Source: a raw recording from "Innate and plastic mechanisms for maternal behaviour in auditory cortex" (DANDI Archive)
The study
Pups away from the nest emit ultrasonic distress calls, and virgin females can learn to retrieve them while co-housed with a mother and litter. The authors imaged calcium in excitatory or inhibitory auditory cortex neurons of female mice during pure tones, pup calls and tempo-morphed calls, to ask how much of the cortex's sensitivity to calls is innate and how experience and oxytocin shape it.

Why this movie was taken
It belongs to a series following mouse NV25 (C57BL/6), a virgin female tested for retrieval every 12 h, from baseline through co-housing; this session is 24 h after she first retrieved pups. Two-photon imaging in vivo shows a calcium indicator (not named) in inhibitory neurons; cells brighten as calcium rises with firing. Prototypical calls (those with the most common inter-syllable interval) were played; the session name lists 71b, j4a and 61f, but sound times are not stored. One grey panel, about 3.9 frames/s, 59.14 s, cut from raw frames 241-474 of 1220; time 0 is the clip start. A 3-frame running mean (0.8 s) and slight spatial smoothing blur fast changes. Contrast is fixed; motion and bleaching are uncorrected. Scale unrecorded; orientation uncertain.

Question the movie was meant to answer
Do inhibitory neurons change in brightness during this period of call playback, and if so which cells, when and for how long?

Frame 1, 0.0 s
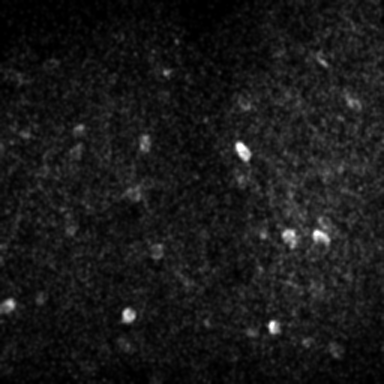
The labelled cells are inhibitory interneurons of the auditory cortex, a sparse GABA-releasing minority scattered among excitatory neurons that remain unseen here. In other studies, sound reaches this cortex through the thalamus, drives both cell classes, and interneurons then limit the size, timing and tuning of excitatory responses. Because firing opens voltage-gated calcium channels, a burst should brighten a soma quickly, and the signal should decay over a second or so as calcium is pumped out and unbinds from the indicator. Playback of prototypical pup calls tests which interneurons are recruited in a virgin female that began retrieving a day ago; experience and oxytocin may have altered this inhibition.

At the outset the population is very uneven. One elongated soma, two round ones and a neighbouring pair stand out, while many others barely exceed the surrounding neuropil, the mesh of fine processes. Several dimmer somata, including one touching the brighter member of the pair, look like rings, as expected where indicator fills the cytoplasm and is excluded from the nucleus. The bright cells may be firing, or may simply hold more indicator or lie better in focus; one frame cannot separate these, so this serves as a reference rather than a true resting baseline.

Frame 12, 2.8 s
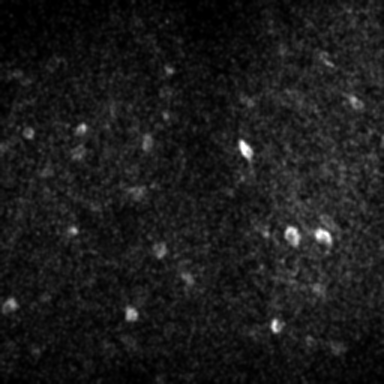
The interneurons give no clear sign of a shared burst over these 2.8 s. The elongated soma and the neighbouring pair stay bright throughout, longer than one brief transient would usually last, which fits steady firing or simply high indicator content.

Several faint somata on the side of the field away from that pair become clearer one after another. A small soma there roughly doubles, peaks near 2.0 s and is already weaker by 2.8 s, as a brief burst followed by calcium clearance might look. A compact one below it and a round one beside it are still brightening. Recruitment by a call is possible, but other cells fade over the same interval, the whole population shifts slightly together, and one member of the pair changes from a patchy profile to a ring around a dark nucleus. The brain probably moved a little, perhaps also in depth. Nuclear exclusion in that bright cell argues against indicator filling its nucleus, a common sign of overexpression. Calcium rises in the clearer cells therefore remain unproven.

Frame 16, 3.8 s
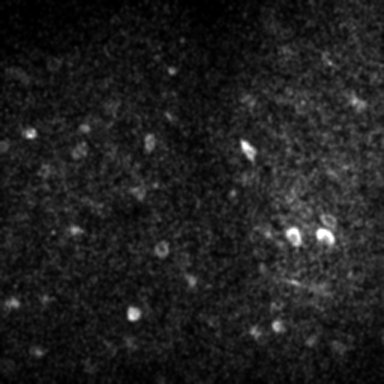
Many interneurons now begin to brighten together, the first sign of a shared rise in this recording. Between 3.3 and 3.8 s the neuropil across the whole field brightens by about a sixth. Since 2.8 s the far-side round soma has roughly doubled, the pair's dim neighbour has gained more than half again, and a small soma beside the bright round one below the pair has more than doubled. A thin process, probably a dendrite, also lights up below the pair from about 3.3 s. Firing in many cells and their processes would explain this pattern.

Not every cell joins: the bright round soma below the pair fades as its small neighbour brightens, and the elongated soma dims. They could be inhibited by other interneurons, or simply be cut at another level. The tissue is sliding sideways at the same time, so depth may change which structures are seen. It explains the widespread rise less well, because neuropil fills every level and should not brighten everywhere when the plane moves slightly. Without sound times, a call response cannot be told from movement or arousal.

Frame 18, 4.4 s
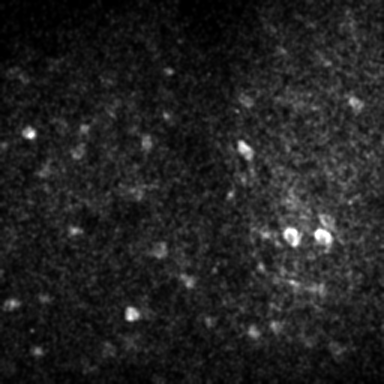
The shared rise reaches its crest. The neuropil is about a third brighter than its usual level for this recording, and 34 of 77 bright sites measured, mostly somata, stand well above their own usual level, with a larger fraction on the pair's side. The far-side round soma keeps climbing, the pair's dim neighbour is about twice as bright as at 2.8 s, and the small soma beside the round one below the pair has more than tripled. Many interneurons firing over the same second, with calcium also filling their processes, is the likeliest reading; a call, the animal's own movement or arousal could each drive it. In visual cortex, for example, running activates several interneuron classes (PMC5030095).

The elongated soma and the round soma below the pair run the other way and dim. The pair cell touching the dim neighbour also changes from a cap towards a near-closed ring, so some change of depth accompanies the rise. However, the tissue has already slid most of the way back from its largest sideways shift, while brightness is still increasing.

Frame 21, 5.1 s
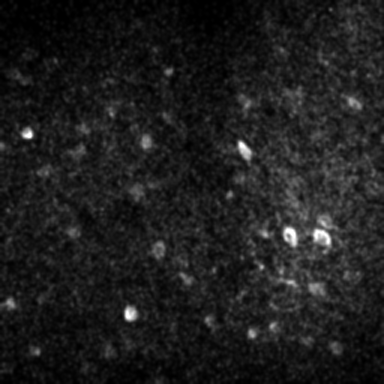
The interneurons are coming off the crest of the shared rise but have not returned to their earlier state. The neuropil has lost roughly half of its extra brightness, while about a third of the measured sites remain clearly raised. The far-side round soma is still brightening and the pair's dim neighbour stays at about twice its earlier level, as sustained firing or slow calcium clearance would allow. The elongated soma and the round soma below the pair remain dim, so the population is not rising uniformly.

The tissue has slid nearly back to its starting position, yet the brightness persists, which argues against the sideways shift as its sole cause. Some change of section continues: the pair cell touching the dim neighbour opens from a nearly closed ring into an arch, its partner tightens around a small dark nucleus, and the patch at the end of the probable dendrite resembles a small soma. A faint loop, probably of fine processes, shows beneath it; raised calcium in those processes could make them visible as well as a new depth.

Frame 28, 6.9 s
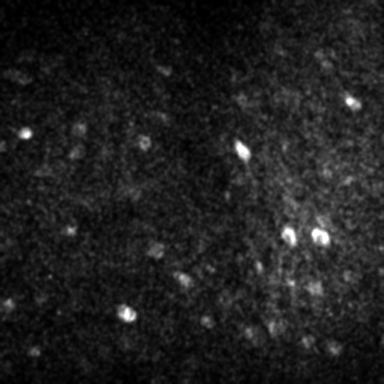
The shared activity has a second crest near 7 s, and different cells now lead it. The neuropil rises again to about a quarter above its usual level, with 29 of 77 measured sites raised. The small oblong soma beyond the elongated one, on the pair's side of the field, strengthens by more than half between about 6.0 and 6.9 s. The round soma below the isolated ring-shaped cell and a small oblong soma between that ring-shaped cell and the dendrite also reach high levels, while the far-side round soma stays bright. Renewed firing on top of calcium left from the first crest fits this.

The elongated soma recovers from its dip. The pair's dim neighbour instead declines after 6 s and the soma below the pair stays low, so recruitment is broad but uneven. Depth may add to single changes: the oblong cell's brightness gathers at one end, the loop of fine processes fades, and the round soma briefly turns two-lobed just as the tissue starts to slide again. Such changes are less able to raise neuropil across the field.

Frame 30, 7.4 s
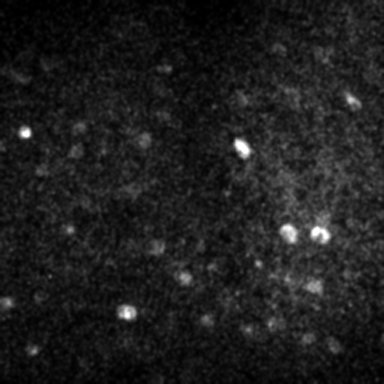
The second crest of shared activity is starting to subside as the tissue lurches. About a quarter of the measured sites are still raised, down from 29 to 21 of 77, and the neuropil is slightly dimmer. The oblong soma beyond the elongated one loses roughly a quarter of its brightness within half a second, but stays well above its level before 6 s, so its rise has not yet ended. Its bright end also shrinks to a narrow streak, so part of the drop may be a change of section. The small oblong soma near the ring-shaped cell stays bright, the far-side round soma reaches its highest level so far, and the elongated soma keeps recovering.

The lurch makes shapes at this moment hard to read. The pair cell farther from the dim neighbour fills out, its partner opens into an arch, and the ring-shaped soma toward the far side blurs into a disc. These fit movement better than calcium, whereas the slower rise and partial fall across many cells fit firing better than movement.

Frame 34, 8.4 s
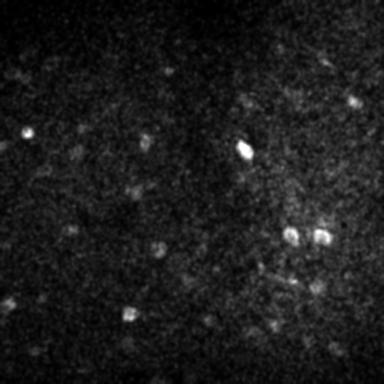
The shared activity is fading, at different speeds in different interneurons. Raised sites fall from 21 to 11 of 77. The round soma below the ring-shaped cell loses about a third of its brightness and the small oblong soma near that ring more than half, as calcium clearance after firing would predict. The far-side round soma declines only slightly. The oblong soma beyond the elongated one shows a small second rise near 8.1 s before settling, and the elongated soma, which dimmed at the first crest, is now at its brightest so far.

The tissue settles after its lurch, which accounts for some changes of form. The pair cell farther from the dim neighbour hollows around its nucleus, and the far-side soma that had blurred is a ring again. The probable dendrite returns in the same place with a bright patch at one end, which suggests a permanent process re-entering the plane, although local dendritic calcium could add to the patch.

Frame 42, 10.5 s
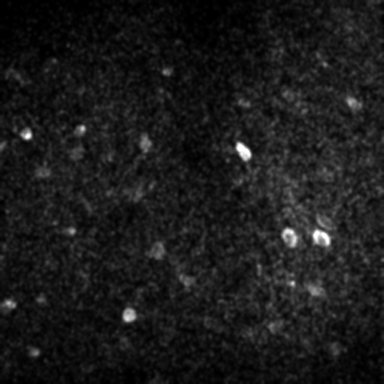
The shared activity ends over these two seconds, leaving a few interneurons active on their own schedule. The neuropil makes one last small bump near 9.5 s and by 10.5 s is close to its usual level, with only 7 of 77 measured sites raised. Calcium is probably being cleared from most cells.

Against that decline, the small soma beside the far-side round cell brightens again: it barely exceeds the neuropil until about 9.2 s, is distinct by 9.7-10.2 s and looks slightly weaker at 10.5 s. It also rose near 2 s, so this is probably intermittent firing by one cell. Its round neighbour keeps its shape while losing about a fifth of its brightness, so a local change of depth is not obvious, though a small cell could enter focus with little effect on that neighbour. Elsewhere section still varies: the pair's dim neighbour sharpens into a thin oval rim and the probable dendrite shrinks to a spot. Without sound times, neither the shared rise nor this later one can be tied to a call.

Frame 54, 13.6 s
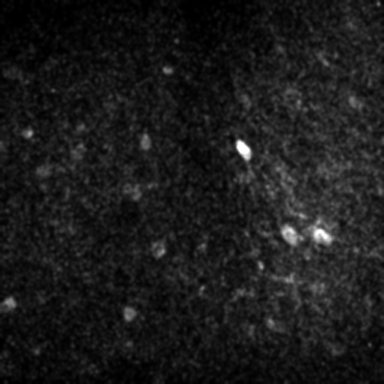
The interneurons are no longer raised as a group, but single cells still rise and fall. The round soma below the isolated ring-shaped cell brightens again to a peak near 12.0 s, then loses more than half of that brightness by 13.6 s. It keeps a compact profile as it does so, which a burst followed by calcium clearance would explain well. The small far-side soma has a second crest near 11.3 s and is almost gone by 12.5 s, so its bright phase lasted some two to three seconds. Its round neighbour falls more slowly, to about a third of its peak at 7-8 s, and the oblong soma beyond the elongated one returns to its starting level.

Around the pair the plane is probably entering a level richer in processes. The probable dendrite lengthens into a line by 12.0 s and seems to have side branches by 13.6 s, fine strands appear between the elongated soma and the pair, and the pair's nuclei become less distinct. Local neuropil calcium could add to this, but the new structure favours depth. The elongated soma stays bright.

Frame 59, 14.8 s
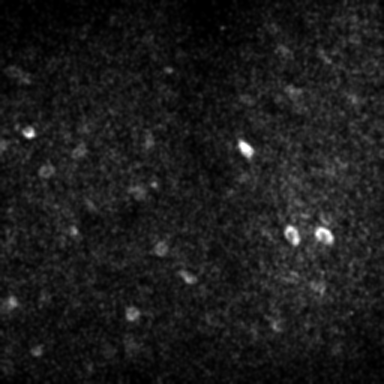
Two interneurons begin clear rises of their own while the plane probably changes level around the pair. The far-side round soma, which had faded after its long bright phase, brightens for a second time and has more than doubled since 13.6 s. A small oblong soma between the isolated ring-shaped cell and the dendrite emerges from near the neuropil level and is clear by 14.6-14.8 s; it too took part in the shared rise of 4-8 s. Renewed firing in both is plausible. However, the round soma looks cup-shaped as it brightens, and the tissue is sliding again, so a new section could contribute.

Most other cells do not join: only 9 of 77 measured sites are raised, and the neuropil gains little. The strands between the elongated soma and the pair fade with the probable dendrite, mostly from 14.3 s. Over the same frames both cells of the pair sharpen into bright rims around dark nuclei. Lower neuropil calcium could add to the fading, but would not by itself open the somata around their nuclei.

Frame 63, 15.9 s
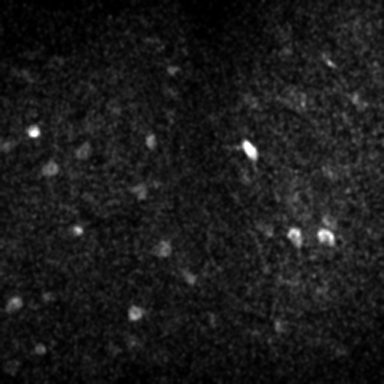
Two interneurons reach peaks while most of the population stays quiet. The small oblong soma between the isolated ring-shaped cell and the probable dendrite is brightest around 15.1-15.4 s and faint by 15.9 s, so its bright phase lasted roughly a second, as a short burst followed by calcium clearance might. The far-side round soma climbs to nearly the level of its first episode and is still near its peak at 15.9 s. A small soma below it strengthens from 15.6 s.

The tissue has now slid sideways slightly farther than it did near 3.6 s, and both cells of the pair open into arches, so section changes could shape single traces. Yet the neuropil stays close to its usual level. A sideways shift of this size is therefore not enough to brighten the whole field, which supports reading the earlier shared rise as calcium. The elongated soma narrows and regains a process at its lower end, with a second at its side, probably its proximal dendrites. Whether calls recruited either brightening cell is unknown.

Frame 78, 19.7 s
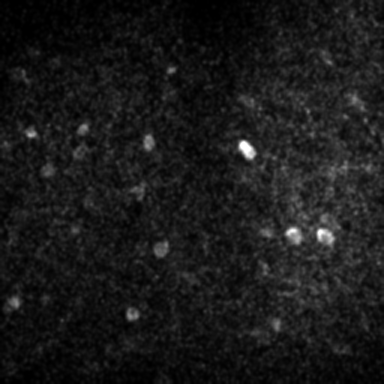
The interneurons show no general burst, but two widely separated cells peak within about half a second, the first pair of coincident candidates for sparse recruitment. A small soma well below the pair is weak at 17.2 s, bright and compact at 17.9-18.4 s, weaker by 18.9 s and dim again at 19.7 s, as a brief burst followed by calcium clearance might look. It is probably the cell that was bright in the first three seconds. The soma between the elongated cell and the far side rises as strongly, peaking near 17.7 s and remaining visible. A shared drive could explain both, as could one movement that brought both into focus, since the tissue is still sliding back.

On the far side the round cell loses more than half of its brightness, ending its second episode over about three seconds, and an oblong soma below it fades. The small soma beside the round cell re-emerges from 17.2 s and persists. A process below the pair reappears around 17.9-18.9 s, and strands develop above the pair by 19.7 s. The elongated soma stays bright throughout, giving no call-like transient.

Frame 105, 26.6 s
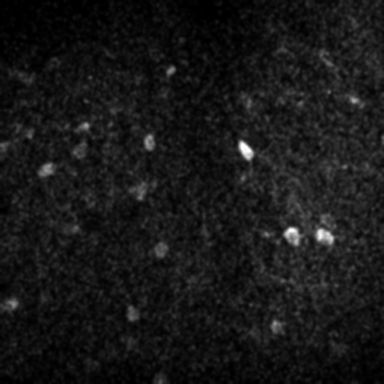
The interneurons show no group burst, but two small somata repeat their earlier behaviour, as intermittent firing would. The one well below the pair is faint at 21.0-23.0 s, bright and compact at 24.3 s, and weaker but still visible by 25.6-26.6 s, about six seconds after its previous peak. The one beside the far-side round cell peaks near 20.5 s, as strongly as near 10-11 s, and again more weakly near 24 s. The soma between the elongated cell and the far side does not peak with the cell below the pair this time, which weakens the idea of a drive shared by those two.

Movement remains a rival explanation near the pair. Strands and spots crowd around it at 20-23.5 s while the section through the pair changes, then largely fade by 24.3 s, just as the cell below peaks, so the plane probably left that level then. On the far side, one oblong soma strengthens gradually from about 22 s and stays brighter, too sustained for one brief burst. The elongated soma, bright until now, starts to dim after about 25 s.

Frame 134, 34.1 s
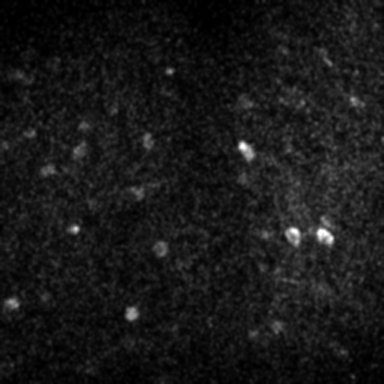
The interneurons show no group burst; single small cells brighten at different times, as sparse, unsynchronised firing might look. A small soma next to the bright cell at the far edge, quiet until now, rises about fivefold near 31.7 s and is back down by 32.8 s. A compact far-side soma is faint until 32.8 s, then bright at 33.5-34.1 s. Both rise and at least begin to fall within about two seconds while most surrounding cells stay steady, which suits brief bursts.

The candidate well below the pair brightens again at 28.7-29.2 s, together with a small neighbour, and both are weaker by 30.2 s. This follows directly on a lurch near 28.3 s that smears the elongated soma and the pair, and a process appears near the ring-shaped cell at the same time, so movement is a strong rival here. The same lurch could also mark a movement of the animal that itself drives interneurons. The elongated soma settles about a third below its level of 16-25 s, so its high signal was not constant; falling calcium, a new section or some bleaching could explain it. No change can be tied to a call.

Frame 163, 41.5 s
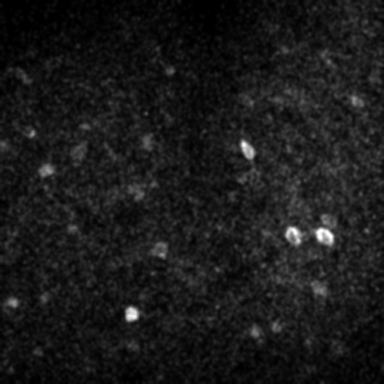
The interneurons still show no group burst, but the compact far-side soma that was bright at 34.1 s now shows its decay. It is faint by 35.3 s and mostly dim to 41.5 s, a drop within about a second that fits calcium clearance after a brief burst. The small soma beside the far-side round cell stands out again at 36.4-36.9 s, adding to its earlier peaks near 2, 10-11, 20.5 and 24 s, so it probably fires intermittently.

The strongest late change is in the round soma below the isolated ring-shaped cell. It loosens into an irregular profile as the tissue lurches near 38 s, recovers, then more than doubles in brightness between 40.2 and 41.5 s. No lurch accompanies that rise, which favours calcium, although its decay is not yet seen and the plane may have moved off its nucleus.

Movement remains a rival elsewhere: the pair smears sideways at 37.9 s, then sharpens. By 41.5 s the dim neighbour is a clear ring, the elongated soma shows a paler centre, and a soma emerges below the pair. No change can be tied to a call.

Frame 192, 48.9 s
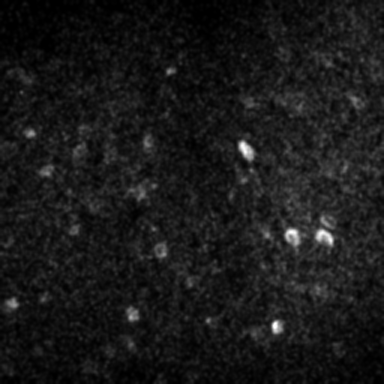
The interneurons fire no strong group burst, but two cells give well-supported candidate calcium rises. The round soma below the isolated ring-shaped cell peaks near 42.2 s, fades through 44.0 s and has lost about half of its brightness by 45.1 s, with only a small rebound near 47.6 s. Its rim was still bright at 42.8-44.0 s, when its dark nucleus was in view, so the plane missing the nucleus cannot alone explain the rise. A few seconds of firing followed by calcium clearance fits. The small soma beside the bright far-edge cell also repeats its brief rise near 42.0 s.

As the round cell goes quiet, the small soma well below the pair climbs from near the neuropil at 45.1 s to very bright at 47.6-48.9 s. The climb begins as the tissue slides back from a sideways shift, and its small neighbour rises modestly near 47.4 s, so movement or a weak common drive may contribute. The neighbour then fades while the candidate stays bright, which favours a signal of its own.

Depth still shifts: a small structure beside the pair is clear only around 45.1-48 s. Neither rise can be tied to a call.

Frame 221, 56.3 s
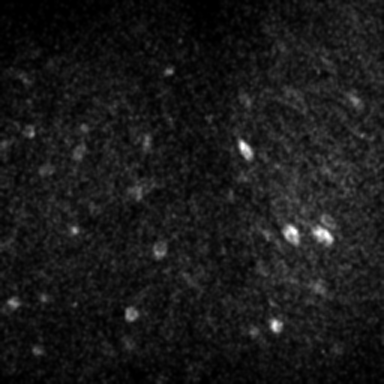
The interneurons still fire no group burst, but the small soma well below the pair completes one rise and fall and starts another, strengthening the case for intermittent firing. It weakens by 50.2 s, is dimmer at 51.5 s and faintest at 53.8 s, then more than doubles to be very bright at 55.0 s and only slightly weaker at 56.3 s. Slow calcium clearance followed by a new burst would fit this quick return. The first drop, near 50 s, follows a small jolt of the tissue, but the new rise comes while the tissue is nearly still, which makes it the cleaner of the two changes.

Depth explains it less well than before: the pair's dim neighbour is a clear ring at 52.7 s, when the candidate is weak, and again at 55.0 s, when it is bright. Uneven deformation could still separate the two cells. A small far-side soma, nearly lost at 50.2-53.8 s, becomes compact and bright by 56.3 s, but the pair smears diagonally then. The round soma below the isolated ring-shaped cell partly recovers at 51.5 s and again from 55.0 s. Without sound times, none of this can be tied to a call.

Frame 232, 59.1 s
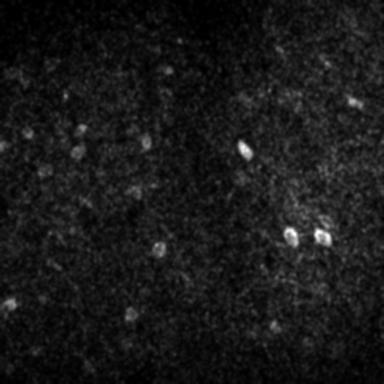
The interneurons end the clip without a strong group burst, and the small soma well below the pair completes another apparent firing episode. It weakens by 56.8 s as the tissue lurches and blurs, holds a middling level to 57.9 s, then falls to a faint spot by 58.6-59.1 s. During that later fall both pair cells keep rims around dark nuclei and their dim neighbour stays ring-shaped. That fits calcium clearance better than loss of focus, although fine strands appear above the pair by 58.6 s, so depth is not fixed.

The lurch is followed near 57 s by a small rise in the neuropil and in one pair cell with its dim neighbour, which could be movement-linked firing or the displacement itself. The compact far-side soma of 56.3 s is almost gone by 56.8 s, too tied to the lurch to count as a calcium decay. The round soma below the isolated ring-shaped cell dims after 58.1 s, while the oblong cell beyond the elongated one and a small far-side soma strengthen.

Over the minute, the evidence favours one broad episode of shared activity, mainly at 3.5-8 s, followed by sparse, intermittent rises in single cells. Whether calls drove either remains unknown.

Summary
Inhibitory interneurons of auditory cortex release GABA and, in other studies, restrain and shape excitatory responses to sound. Firing admits calcium, so the indicator should brighten a soma quickly and fade as calcium is cleared. The main event here is a shared rise from about 3.5 to 8 s, trailing to about 10 s. Neuropil across the field brightened by about a third at 4.4 s and by a quarter near 7 s, and up to 34 of 77 measured sites, mostly somata, rose with it. The elongated soma and the soma below the pair dimmed instead. Later, single cells rose at different times. The far-side round soma rose about fivefold, staying bright at about 4-11 s and again at 14.6-17 s. The soma below the pair was bright at 0-3.6 s and again near 18, 24.3, 29, 47-50 and 55-56.5 s. The pair stayed bright throughout; the elongated soma settled about a third lower after 29 s. Brain movement adds changes that are not calcium.

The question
Yes, some interneurons change in brightness, both together and singly. The shared rise is the strongest evidence: it exceeds what chance overlap would give, involves neuropil as well as somata, and outlasts the sideways shift that accompanied its start. Similar shifts near 15.9 and 45 s brought no comparable rise. The best single-cell candidates are the far-side round soma, the soma below the pair (especially its rise at 54-55 s, in nearly still tissue), the round soma below the isolated ring-shaped cell (41-44 s), and small far-side somata with peaks of one to three seconds (near 2, 10-11, 20.5 and 36.4 s in one; 31.7 and 42.0 s in another; 33.5 s in a third). Depth changes remain possible for each. Whether calls drove any rise cannot be answered without sound times. Nor can one session show an effect of retrieval experience.

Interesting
1. The shared rise could be a call response or a change of state. Running raises activity in several interneuron classes in visual cortex (PMC5030095), and movement is reported to engage VIP interneurons in auditory cortex (PMC6751373). Neuropil surges of similar size recur in another recording from this mouse and in one from another mouse, without a clear regular rhythm. Confidence: moderate to high that it is calcium; low for its cause. Aligning traces with sound, running and pupil records, alongside a calcium-insensitive marker, would test it.

2. During the shared rise the elongated soma and the soma below the pair dimmed. Some interneurons may have inhibited others: connections from somatostatin to parvalbumin cells are known in cortex (PMC4641469). A new section through these two cells could look the same. Confidence: low. Volumetric imaging over repeated episodes and silencing one interneuron class would test it.

3. The soma below the pair and a small far-side soma brighten repeatedly at uneven intervals, mostly at different times from each other. They could be call-tuned, spontaneously active or driven by arousal. Confidence: moderate that it is calcium, low that it is call-driven. Repeated playback with known sound times, and staining for parvalbumin, somatostatin and VIP, would test it.

